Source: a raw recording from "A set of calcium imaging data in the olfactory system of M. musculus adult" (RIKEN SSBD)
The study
Two-photon GCaMP imaging in living adult mice, at several stages of the olfactory system (sensory neurons, their axon terminals in glomeruli, mitral/tufted cells), compares activity during nasal airflow and during odors at several dilutions.

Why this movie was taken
It is one trial of a benzaldehyde/valeraldehyde series under continuous or periodic (artificial sniff) airflow. Here the labels imply benzaldehyde 1:100 with continuous airflow; the odor itself may be pulsed. The signal is inferred to come from mitral/tufted cell dendrites in glomeruli; GCaMP variant and mouse genotype are not given. Both panels show the same 509 x 24 µm strip, 0.66 µm per pixel before 3x enlargement. Top: gray fluorescence, lightly smoothed. Bottom: dF/F against the mean of 47-52 s, blurred by 4 µm: black no change, red +30%, yellow +80%, white +150% or more, blue -25%, cyan -50%. The 207 frames, 0.106 s apart, each average three scans and cover 47.0-68.8 s of a 76 s recording. Odor onset, about 54 s, is only inferred from other sampled trials; offset is unknown. There is no motion or bleaching correction, so tissue shifts can mimic dF/F changes, and detector offset is not subtracted.

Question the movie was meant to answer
Does fluorescence in this strip change around the odor period under continuous airflow, and if so where, when and in which direction?

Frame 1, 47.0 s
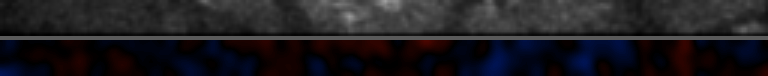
The strip probably crosses several glomeruli of the olfactory bulb, where sensory axons carrying one odorant receptor type converge onto the apical dendritic tufts of mitral and tufted cells. Odorant binding in the nose makes the sensory neurons fire and release glutamate onto these tufts. Calcium then enters the dendrites and GCaMP brightens. Periglomerular and short-axon cells feed inhibition back within and between glomeruli, so an odor can excite some tufts and suppress others. Other work shows that airflow itself drives many sensory neurons and, through them, mitral/tufted dendrites (PMC13116878), which normally helps lock bulb activity to each sniff. Steady airflow should remove that rhythm, although the odor itself may still arrive in pulses, so this trial asks how the tufts answer benzaldehyde when airflow no longer provides the beat.

At 47.0 s, about 7 s before the inferred odor onset, the tufts appear to be at rest under airflow. Resting GCaMP marks brighter patches of roughly 100 µm, a plausible glomerular size, separated by dimmer gaps. Deviations from baseline are weak, patchy and of both signs, and one patch sits slightly low across much of its width. This could be ongoing spontaneous activity, but photon noise or slight tissue movement would look similar. Since this frame belongs to the reference window, near-zero change is expected and does not mean the cells are silent.

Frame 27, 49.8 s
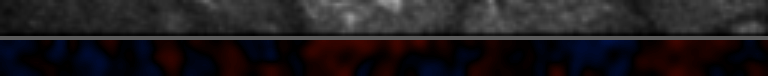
The tufts stay at rest under steady airflow, with no sustained rise or fall in GCaMP by 49.8 s, still about 4 s before the inferred odor onset. The patch that sat low at 47.0 s is not held suppressed: it drifts slightly above baseline around 48.0-48.4 s, then falls slightly below again by 48.8 s. The brightest patch also rises faintly in the middle of the interval, but these swings are well under 30% and reverse within about a second.

Because the deviations often span much of a patch, independent photon noise is probably not the whole explanation. Dendrites within one glomerulus share sensory input and are electrically coupled, so weak spontaneous activity could move them together. Slight focus shifts from breathing could do the same, especially as more than one patch rises at once. The resting pattern of bright patches is unchanged, so this flicker sets the level an odor response must exceed.

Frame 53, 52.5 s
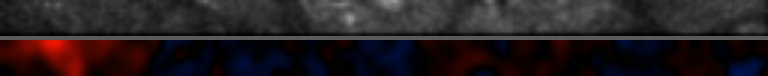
Calcium has probably just risen together across the dendrites of one glomerulus. After staying within flicker through 52.1 s, GCaMP in the dim tuft at one end of the strip climbs by 52.5 s to about 30% above baseline at its strongest spot. A weaker rise spans roughly 100 µm and stops fairly abruptly where the next region begins. The fixed landmarks elsewhere hold position, and neighbouring tufts show only weak deviations of both signs, so a shift of the whole tissue is an unlikely cause, though a local focus change remains possible.

Glomerulus-wide bursts are known from other work: external tufted cells fire spontaneously, and electrical coupling and glutamate spillover recruit mitral and tufted dendrites sharing the tuft. Such a burst would fit a rise about 1.5 s before the inferred odor onset. Alternatively, benzaldehyde may have arrived earlier than inferred, driving the most sensitive glomerulus first. Persistence and spread to other tufts would favour odor; rapid decay would favour a spontaneous burst.

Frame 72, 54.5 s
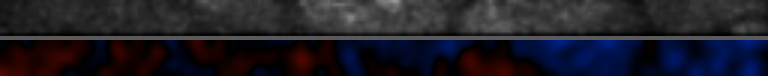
The calcium rise in the dim end tuft was brief. GCaMP there falls to less than half its peak by 52.8 s and is back within flicker by 53.1 s, without spreading to neighbouring tufts. Calcium entry must therefore have stopped almost at once, with pumps and exchangers clearing the ion as fast as the sensor could report. This favours a spontaneous, glomerulus-wide burst over early benzaldehyde arrival, though a momentary local focus change would also fit.

No tuft shows a clear odor-driven rise by 54.5 s, about half a second after the inferred onset; the faint new rise in the end tuft is within flicker. Weak dips, all under 25%, cross the brightest tuft at 53.9-54.2 s, then lie over part of its bright neighbour and the far end at 54.5 s. Periglomerular and short-axon inhibition could lower calcium this way. However, a similar dip at 53.1 s had reversed by 53.6 s, and fine landmarks blur at times, so slight movement is as likely. Only a dip that persists in one tuft would point to suppression.

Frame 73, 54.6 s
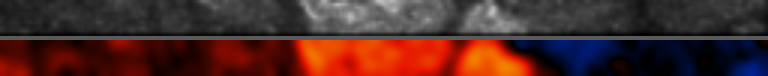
Two neighbouring glomeruli have switched on together: calcium has surged into their mitral/tufted dendrites within about 0.1 s. GCaMP in the brightest tuft, weakly dipped just before, jumps to about 35-40% above baseline across about 100 µm, so that dip was not lasting suppression. An adjacent tuft about 50 µm wide rises slightly more. A weaker gap separates them, and their outer borders are sharp, so tissue movement is an unlikely main cause.

The dim end tuft and the weak patch between it and the brightest tuft rise at the same moment. Their gain is only about 10%, but it exceeds their resting flicker several-fold, so sensory drive has probably begun to reach them too.

Benzaldehyde is the probable trigger, given the inferred onset near 54 s. Converging sensory axons would release glutamate onto each tuft, while electrical coupling and glutamate spillover synchronise its dendrites. A shared spontaneous burst is still possible until the rise proves sustained.

The earlier "bright neighbour" is probably more than one glomerulus, since only its nearer part responds. Beyond it, the weak dip persists but preceded this surge, so it is not evidence of inhibition evoked by these tufts.

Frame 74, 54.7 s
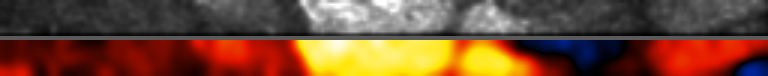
Benzaldehyde is now probably recruiting more glomeruli while calcium keeps flowing into the first two. GCaMP in the brightest tuft more than doubles its rise, reaching about 100% above baseline, and its 50 µm neighbour reaches about 75-80%. Neither has begun to plateau, so the sensory axons are probably still driving these dendrites, although sensor lag may add to the climb.

A separate tuft near the far end rises from near or slightly below baseline to about 30% across roughly 60-70 µm, about 0.1 s behind the first pair. Activation of tufts this far apart favours odor over a local spontaneous burst. Lower receptor sensitivity to benzaldehyde could explain the delay. The weak patch on the other side of the brightest tuft doubles to about 25%, so its small rise with the first pair was real. The end tuft edges up only slightly, to about 12%, as if its dendrites receive input but have not yet fired together.

The far end's earlier dip was therefore mostly not lasting suppression. Between the responding tufts, a weak dip survives in a smaller area; lateral inhibition is possible but unproven.

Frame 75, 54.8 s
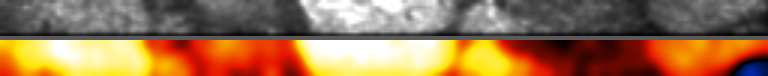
The dim end tuft now fires almost all at once. After two frames held near 10%, its GCaMP jumps to about 120% above baseline within about 0.1 s, across the same 100 µm or so that rose briefly at 52.5 s. Its weak rise began with the first pair, so benzaldehyde input probably reached it equally early, and the roughly 0.2 s delay may be the time its coupled tufted and mitral dendrites needed to reach threshold for a shared burst. Low resting fluorescence also enlarges the percentage, but the raw signal clearly brightens and its border is sharp, arguing against movement.

Calcium is still building in the brightest tuft, now about 130%, while the climb of its 50 µm neighbour slows near 80%, perhaps as local inhibition begins to balance its drive. The far-end tuft reaches about 45-50%, and the weak patch beside the brightest tuft reaches about 40%.

The dip between responding tufts has gone, so it was not lasting suppression. Only a small far-end corner stays low; landmarks there have slid by a little under 1 µm since rest, so tissue drift probably explains it.

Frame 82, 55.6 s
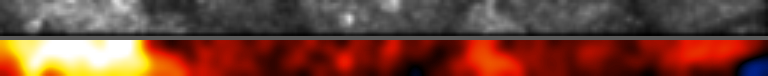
The glomeruli are answering in separate pulses, not one sustained rise. The end tuft peaks near 150% at 54.9 s, falls to about 35% by 55.4 s, then surges again by 55.6 s. The 50 µm neighbour peaks near 80% at 54.8 s, dips to about 35% and returns to about 70% at 55.4 s, and the far-end tuft follows in step at about 40-45%. Three tufts thus repeat after about 0.55-0.65 s. The artificial sniff used elsewhere in this series lasts 0.6 s, so benzaldehyde probably arrives in pulses at that interval although airflow is labelled continuous. A burst-and-recovery cycle inside each tuft could look alike until more beats are seen.

The brightest tuft also peaks near 54.9 s but decays to about 10-15% by 55.6 s without refiring. In other benzaldehyde trials of the series it skips the same beat, so strong inhibition or adaptation after its large first response probably blocks the second pulse.

Tissue has slid by only about 1 µm since rest, so movement cannot explain the large bursts, though it does account for the small low far-end corner.

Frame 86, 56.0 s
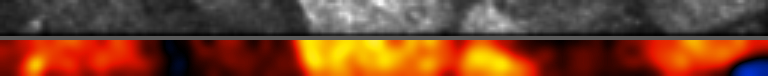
The brightest tuft has fired a second burst, so its silence at 55.6 s was a long pause and not the end of its response. GCaMP there sits near baseline at 55.7-55.8 s, reaches about 15% at 55.9 s, then jumps to about 65% across its full 100 µm by 56.0 s. Its 50 µm neighbour starts to climb earlier, from about 20% to 40% by 55.9 s and about 65% at 56.0 s, and the far-end tuft rises to about 40-45%.

The neighbour has now risen near 54.6, 55.4 and 56.0 s, while the brightest tuft skipped the middle rise. Benzaldehyde probably still drives both through the same pulses, about 0.6 s apart, with each glomerulus's own inhibition and recovery deciding which pulses it answers.

The end tuft moves the opposite way, falling from its 55.6 s burst to about 30% in 0.4 s as calcium clears. One small bright structure within it stays near 60-70%, perhaps a cell body or thick dendrite with slower clearance. Lateral inhibition could enforce this alternation, but one cycle cannot show it.

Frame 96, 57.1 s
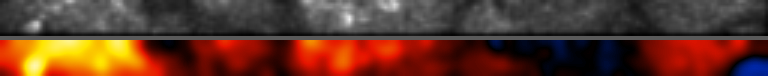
The end tuft keeps a steady beat and the brightest tuft begins to answer on it. In the end tuft, bursts near 56.2 and 56.8 s reach about 150%, separated by a fall to about 40%, with about 65% left at 57.1 s. Its bursts have stayed about 0.6 s apart since 54.9 s, the length of one artificial sniff in this series, which favours odor pulses over a free-running rhythm. The brightest tuft peaks near 115-120% at 56.2-56.3 s, falls to about 75% by 56.5 s, rises again to about 80-95% with the end tuft's 56.7 s burst, then declines to about 25%. Calcium has not cleared when the second pulse comes, so the smaller response rides on the first; benzaldehyde input there may also be adapting.

The 50 µm neighbour and far-end tuft fall as the end tuft fires, then recover to about 50% and 37% in its 56.6 s trough. This repeats the alternation. Breathing-linked focus shifts are an unlikely cause, because no 0.6 s rhythm was present before the odor.

A small patch in the gap beside the end tuft brightens with its bursts, probably a juxtaglomerular cell or dendrite sharing its drive. The shallow dips between responders at 57.1 s remain within flicker.

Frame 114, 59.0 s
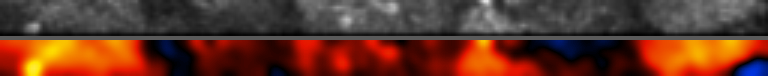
The tufts have settled into two groups that fire in alternation. The end tuft bursts to about 150% at 57.4, 58.0 and 58.6 s, falling to roughly 40-45% between bursts. The brightest tuft locks to it within a frame, peaking near 60-80% on the same three cycles and falling to about 15% by 59.0 s. The 50 µm neighbour and far-end tuft peak in the troughs at 57.8, 58.4 and 59.0 s, each near 40-45% every time, which is about 0.2-0.25 s before the next burst of the first pair.

The neighbour borders the brightest tuft yet pairs with the distant far-end tuft, so distance does not set phase. The beat is 0.61 s, matches the series' 0.6 s artificial sniff and was absent before the odor, so pulsed benzaldehyde delivery is the likeliest pacemaker. Mitral/tufted cells are known to follow odor pulses (PMC9145232), with glomerulus-specific input timing (PMC8059884). In periodic-airflow trials of this series, the neighbour and far-end tuft already beat with each sniff before odor, so airflow-sensitive input may set their early phase.

The gap patch beside the end tuft flashes with every burst, supporting shared drive. The far-end corner stays low regardless of phase, as slow tissue drift would leave it.

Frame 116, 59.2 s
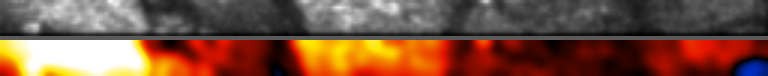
The two groups of tufts swap again on schedule: mitral/tufted dendrites of the end tuft and the brightest tuft fire together while calcium falls in the other pair. About 0.6 s after its last burst, the end tuft edges up from about 45% to 60%, then reaches about 150% by 59.2 s. The brightest tuft climbs across its full width from about 15% to 55%. Another shared cycle at the same spacing strengthens the case that one pulsed drive paces them, and the gap patch flashes with them again.

The 50 µm neighbour slips from about 38% to 33% at 59.1 s, then to about 15%; the far-end tuft falls from about 45% to 38% and then 20%. Their decline and the first small rise of the firing pair appear in the same frame, so the order cannot show whether this surge's inhibition starts the fall. Input timed earlier in each pulse fits as well, and inhibition could hasten the end of it. The neighbour halves within 0.1 s, quick even for GCaMP, but in-plane tissue wobble on this beat is under about 0.2 µm, so movement is an unlikely cause. The far-end corner stays low.

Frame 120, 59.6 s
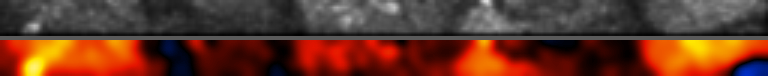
The tufts complete the hand-over: calcium clears from the end tuft and the brightest tuft while the opposite pair fires. GCaMP in the end tuft holds near 130-150% through 59.3 s, then falls to about 45% by 59.6 s. The brightest tuft drops from about 60% to 17%. The far-end tuft turns up first, by 59.4 s, reaching about 50%. The 50 µm neighbour sinks to around baseline before climbing to about 40%, mostly in the last 0.1 s.

The far-end tuft therefore leads its partner by up to about 0.1 s, and starts while calcium in the first pair is still high. Probably each tuft receives its own timed drive from the odor pulse; simple release from the first pair's inhibition could still contribute, since GCaMP outlasts firing.

A small spot at the neighbour's edge stays raised through the trough. The tissue has slid by about 3 µm since rest, so this is more likely a bright structure brought into the strip than a separately active cell. The dips beyond it are shallow and mostly reverse.

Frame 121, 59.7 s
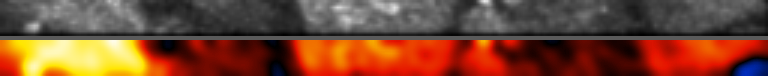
The end tuft and the brightest tuft fire together again, about 0.6 s after their last burst began. Between 59.6 and 59.7 s, GCaMP climbs from about 45% to 100% above baseline in the end tuft, and from about 17% to 40% across the brightest tuft's full 100 µm, right up to its borders. Probably one odor pulse brings each set of coupled dendrites to burst threshold within the same 0.1 s, because the weakly active gap between them shows no wave travelling across.

The opposite pair is already turning down: the 50 µm neighbour slips from about 40% to 27%, and the far-end tuft from about 48% to 29%. Their turn was therefore brief. Inhibition from the firing pair could cut it short, but these falls share the same frame as the surge, so their order is unresolved. An early, short input to the far-end and neighbouring tufts on each pulse would give the same sequence without inhibition. The far-end corner remains low.

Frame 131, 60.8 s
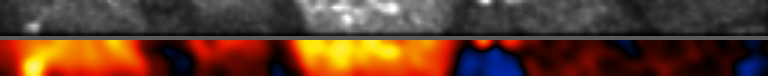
The alternation runs for one more cycle and then stops, because the brightest tuft stays active while its opposite pair fails to fire on time. The end tuft bursts to about 150% at 59.8 and 60.4 s, with the brightest tuft reaching about 63% and then 82%, the second time about 0.1 s late. Between these, at 60.1-60.2 s, the far-end tuft rises to about 45% and the 50 µm neighbour to about 40%. The far-end tuft again leads, already climbing at 60.0 s while the neighbour sits near baseline.

By 60.8 s calcium has drained from the end tuft to about 45%, yet the brightest tuft holds near 60%, having fallen to about 20% in the 60.2 s trough. The far-end tuft is near baseline and most of the neighbour sits about 10-15% below, when both were due to fire again. The odor pulses have probably ended: the 60.4 s burst is the end tuft's tenth, and it also gives ten in the other trials of the series examined. The brightest tuft's last response outlasts the others in those benzaldehyde trials too, perhaps because no further pulse recruits the inhibition that cuts it short. Tissue drift contributes to the neighbour's dip.

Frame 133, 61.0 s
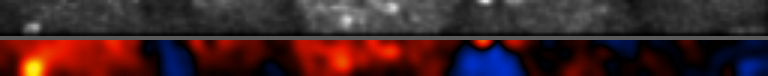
The shared beat has now been missed, as all the responding tufts lose calcium or stay quiet together. The brightest tuft's prolonged response ends: GCaMP falls across its whole width from about 60% to 18% within 0.2 s. The end tuft declines from about 45% to 20%, although its 0.6 s spacing predicted another burst at about 61.0 s. One small bright structure within it stays near 75%, again fitting a cell body or thick dendrite that clears calcium slowly.

The opposite pair does not take over. The far-end tuft stays near baseline and most of the 50 µm neighbour sits about 15-20% below it. Its low signal outlasts most of the brightest tuft's activity, so inhibition from that tuft would have to be long-lasting; lost excitation fits as well, and tissue drift contributes.

Benzaldehyde pulses have probably ended, leaving the dendrites without drive. The series supports this: the burst train lasts about 6 s in the other trials examined, even when it begins some 0.4-0.5 s later, as a fixed odor delivery would produce and a chance breathing pause would not.

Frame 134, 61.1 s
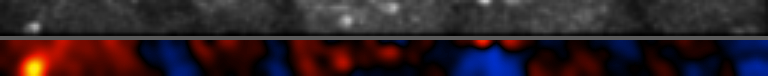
Calcium keeps draining from the tufts and no new burst replaces it, so the train has stopped and not merely slipped. The brightest tuft falls from about 18% to 5%, leaving only a few spots nearer 20%, perhaps thicker dendrites or cell bodies that clear calcium more slowly. The end tuft falls from about 20% to 13%, while its bright structure stays near 70%. About 0.65 s has now passed since the end tuft's last burst, and the rise of the next one is overdue.

Most of the 50 µm neighbour remains about 15-20% below baseline although the brightest tuft has almost finished its response. Inhibition would therefore have to outlast that activity; withdrawn excitation and tissue drift fit at least as well. The far-end tuft stays near baseline, so it does not rebound when its opposite pair goes quiet. This weakens simple release from inhibition as the cause of its earlier bursts and favours direct drive by each odor pulse. With that drive gone, pumps and exchangers are probably just clearing what the last burst left.

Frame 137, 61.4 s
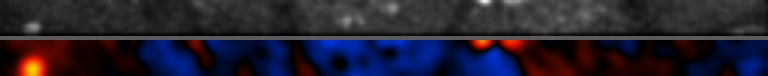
Calcium in the brightest tuft now sinks below its resting level instead of rising into another burst. Starting just above baseline, GCaMP drops across most of its roughly 100 µm width to about 10% below by 61.3 s, then changes little. Its dendrites may have entered an after-burst pause, with lasting periglomerular inhibition or lost airflow drive removing calcium that was present at rest. The tuft is still dimmer than at rest when its fine structures are compared at their shifted positions, so the roughly 3 µm sideways drift alone does not explain the dip, though a focus change remains possible. The weaker patch between it and the end tuft slips only about 3% below baseline, while tissue beyond the 50 µm neighbour stays slightly above, so uniform bleaching is unlikely.

The end tuft drains to about 5% above baseline, roughly 1 s after its last burst, and its bright structure eases to about 60%, consistent with slow clearance. Most of the neighbour stays about 10-18% low, with fixed bright spots at its edge where drift has brought new structure into the strip. The far-end tuft does not rebound, as expected once the odor pulses have ended.

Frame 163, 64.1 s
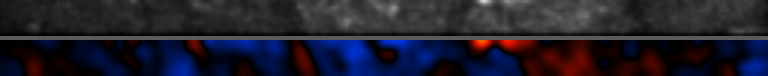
The odor response has ended, apart from one weak afterthought in the brightest tuft. From about 10% below baseline, GCaMP there climbs across its whole 100 µm to just above baseline at 62.1 s, then sinks to about 12% below by 63.1 s, while no other tuft moves. The confinement to one tuft argues against focus, and a repeat trial shows the same rise at the same delay, about 1.6 s after that tuft's last response. Its dendrites probably recover excitability briefly before inhibition or reduced input lowers calcium again. No other burst occurs, so benzaldehyde pulses have very probably stopped.

The small bright structure in the end tuft fades smoothly in place, from about 60% to 10% above baseline, roughly halving each second. The surrounding dendrites were near baseline by 61.6 s. This fits a cell body clearing calcium slowly because of its larger volume, with no strong new firing to refill it.

The low part of the 50 µm neighbour eases from about 15% to 7% below baseline, so some of its dip was a passing loss of calcium. The bright spots at its edge and the raised tissue beyond persist, as the roughly 3 µm drift would leave them.

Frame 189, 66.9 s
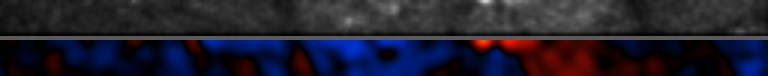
The tufts remain in a quiet state after the odor response. No glomerulus bursts or resumes alternating at any point between 64.1 and 66.9 s, which fits benzaldehyde having ended. The end tuft holds within about 3% of baseline, so its dendrites have cleared the calcium they gained, and its small structure reaches baseline too.

The brightest tuft has not recovered: GCaMP there stays roughly 10% low, and the weaker patch beside it is about 4% low. The same fine pattern persists with its roughly 3 µm shift, but matching structures at their new positions does not remove the dip, and a repeat trial shows this tuft brighter at rest in nearly the same tissue position. Lasting inhibition, or reduced spontaneous and airflow input after strong drive, is therefore a reasonable cause, though a small focus change cannot be excluded. In other work, suppressed calcium in mitral/tufted dendrites was nearly always matched by suppressed glutamate input (PMC8059884), which would favour reduced drive.

The 50 µm neighbour continues to recover, with only its lower part about 5% low. The steady bright spots at its edge and the raised tissue beyond remain signs of drift.

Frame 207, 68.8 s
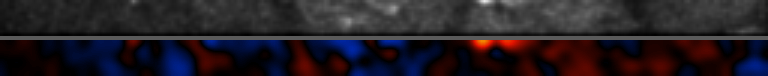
The tufts stay quiet to the end of the clip. No glomerulus bursts or resumes alternating between 66.9 and 68.8 s, about 8 s after the last clear burst, which again fits benzaldehyde having ended. The end tuft holds near its pre-odor level, so its dendrites carry no lasting calcium load.

The brightest tuft finally eases toward baseline, from about 9% below at 66.9 s to 6-7% by 68.2 s and 2% at 68.8 s, with the remaining dip mostly at one edge. The neighbour rises slightly above its resting level over the same time. Fading inhibition or returning spontaneous and airflow drive could do this. The bright spots at the neighbour's edge and the low far-end corner stay fixed, as tissue displacement would leave them, so the recovering part of the dip behaves differently from the part caused by drift. The raised tissue beyond the neighbour weakens at 67.5 s and returns by 67.8 s, within flicker.

Around the inferred odor period, then, the strip shows strong, reversible excitation in pulses 0.6 s apart with glomerulus-specific timing, followed by a modest lowering of the brightest tuft that lasts several seconds and is probably, but not certainly, a real loss of calcium.

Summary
Each glomerulus pools sensory axons carrying one receptor type onto mitral/tufted dendrites. Their coupling and local inhibition shape shared firing, which GCaMP reports as calcium.

Before 54.5 s the tufts stay near rest, except for a brief rise in the end tuft at 52.5 s. At 54.6 s the brightest tuft and its 50 µm neighbour switch on together, while the end tuft and a weak patch rise by about 10%. The far-end tuft follows at 54.7 s, and the end tuft bursts at 54.8 s, probably driven by benzaldehyde.

The response then breaks into bursts 0.61 s apart. The end tuft fires ten times. The brightest tuft skips the second beat, then fires with the end tuft from about 56.2 s, while the neighbour and far-end tuft peak about 0.2-0.25 s earlier in each cycle. This beat matches the series' 0.6 s artificial sniff and is absent before the odor, so the odor was probably delivered in pulses. The last burst comes at 60.4-60.5 s, and calcium has mostly cleared by 61.4 s. Only a weak rise in the brightest tuft at 62.1 s interrupts the quiet, and that tuft then sits about 10% low until it recovers near 68.5 s.

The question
Yes: the tufts change strongly around the inferred odor period, mainly by excitation. Strong responses begin at 54.6-54.8 s in four separate regions. They reach 150% or more in the end tuft, about 130-150% in the brightest tuft, roughly 80% in the neighbour and about 45-50% in the far-end tuft. The 54.7 and 59.0 s frames show this against rest at 47.0 s. The response is largely over by 61.0-61.4 s.

The answer is clear for where, when and excitation, but partial for suppression. The brightest tuft's later dip survives allowance for a roughly 3 µm sideways drift that began with the odor, and fades by the end, so it is probably real, though a focus change is not excluded. The neighbour's dip is partly drift. Without recorded odor timing or an airflow-only trial, benzaldehyde remains the probable cause.

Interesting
1. Tufts keep different phases of one 0.6 s beat, and phase does not follow distance. Odor pulsing is the likely pacemaker: the end tuft gives ten bursts over about 6 s in the other trials examined, with continuous or periodic airflow. Each glomerulus's own input timing and inhibition probably set its phase. I am confident of the rhythm, less so of what sets the phase. Record odor valve, airflow and respiration, then block inhibition locally.

2. The brightest tuft skips the second pulse, gives a prolonged last response and shows a weak rise about 1.6 s after it. The skip and long last response recur in the other benzaldehyde trials, and the late rise also recurs. Strong self-inhibition or adaptation after a large first response is my guess. Image glutamate release and calcium together in this glomerulus, with and without GABA receptor block.

3. A small structure in the end tuft loses calcium slowly, roughly halving each second after 61.4 s, while the surrounding dendrites clear sooner. It may be a cell body or thick dendrite. The slow fade is fairly secure, its identity is not. Image a z-stack with sparse labelling and compare decay.

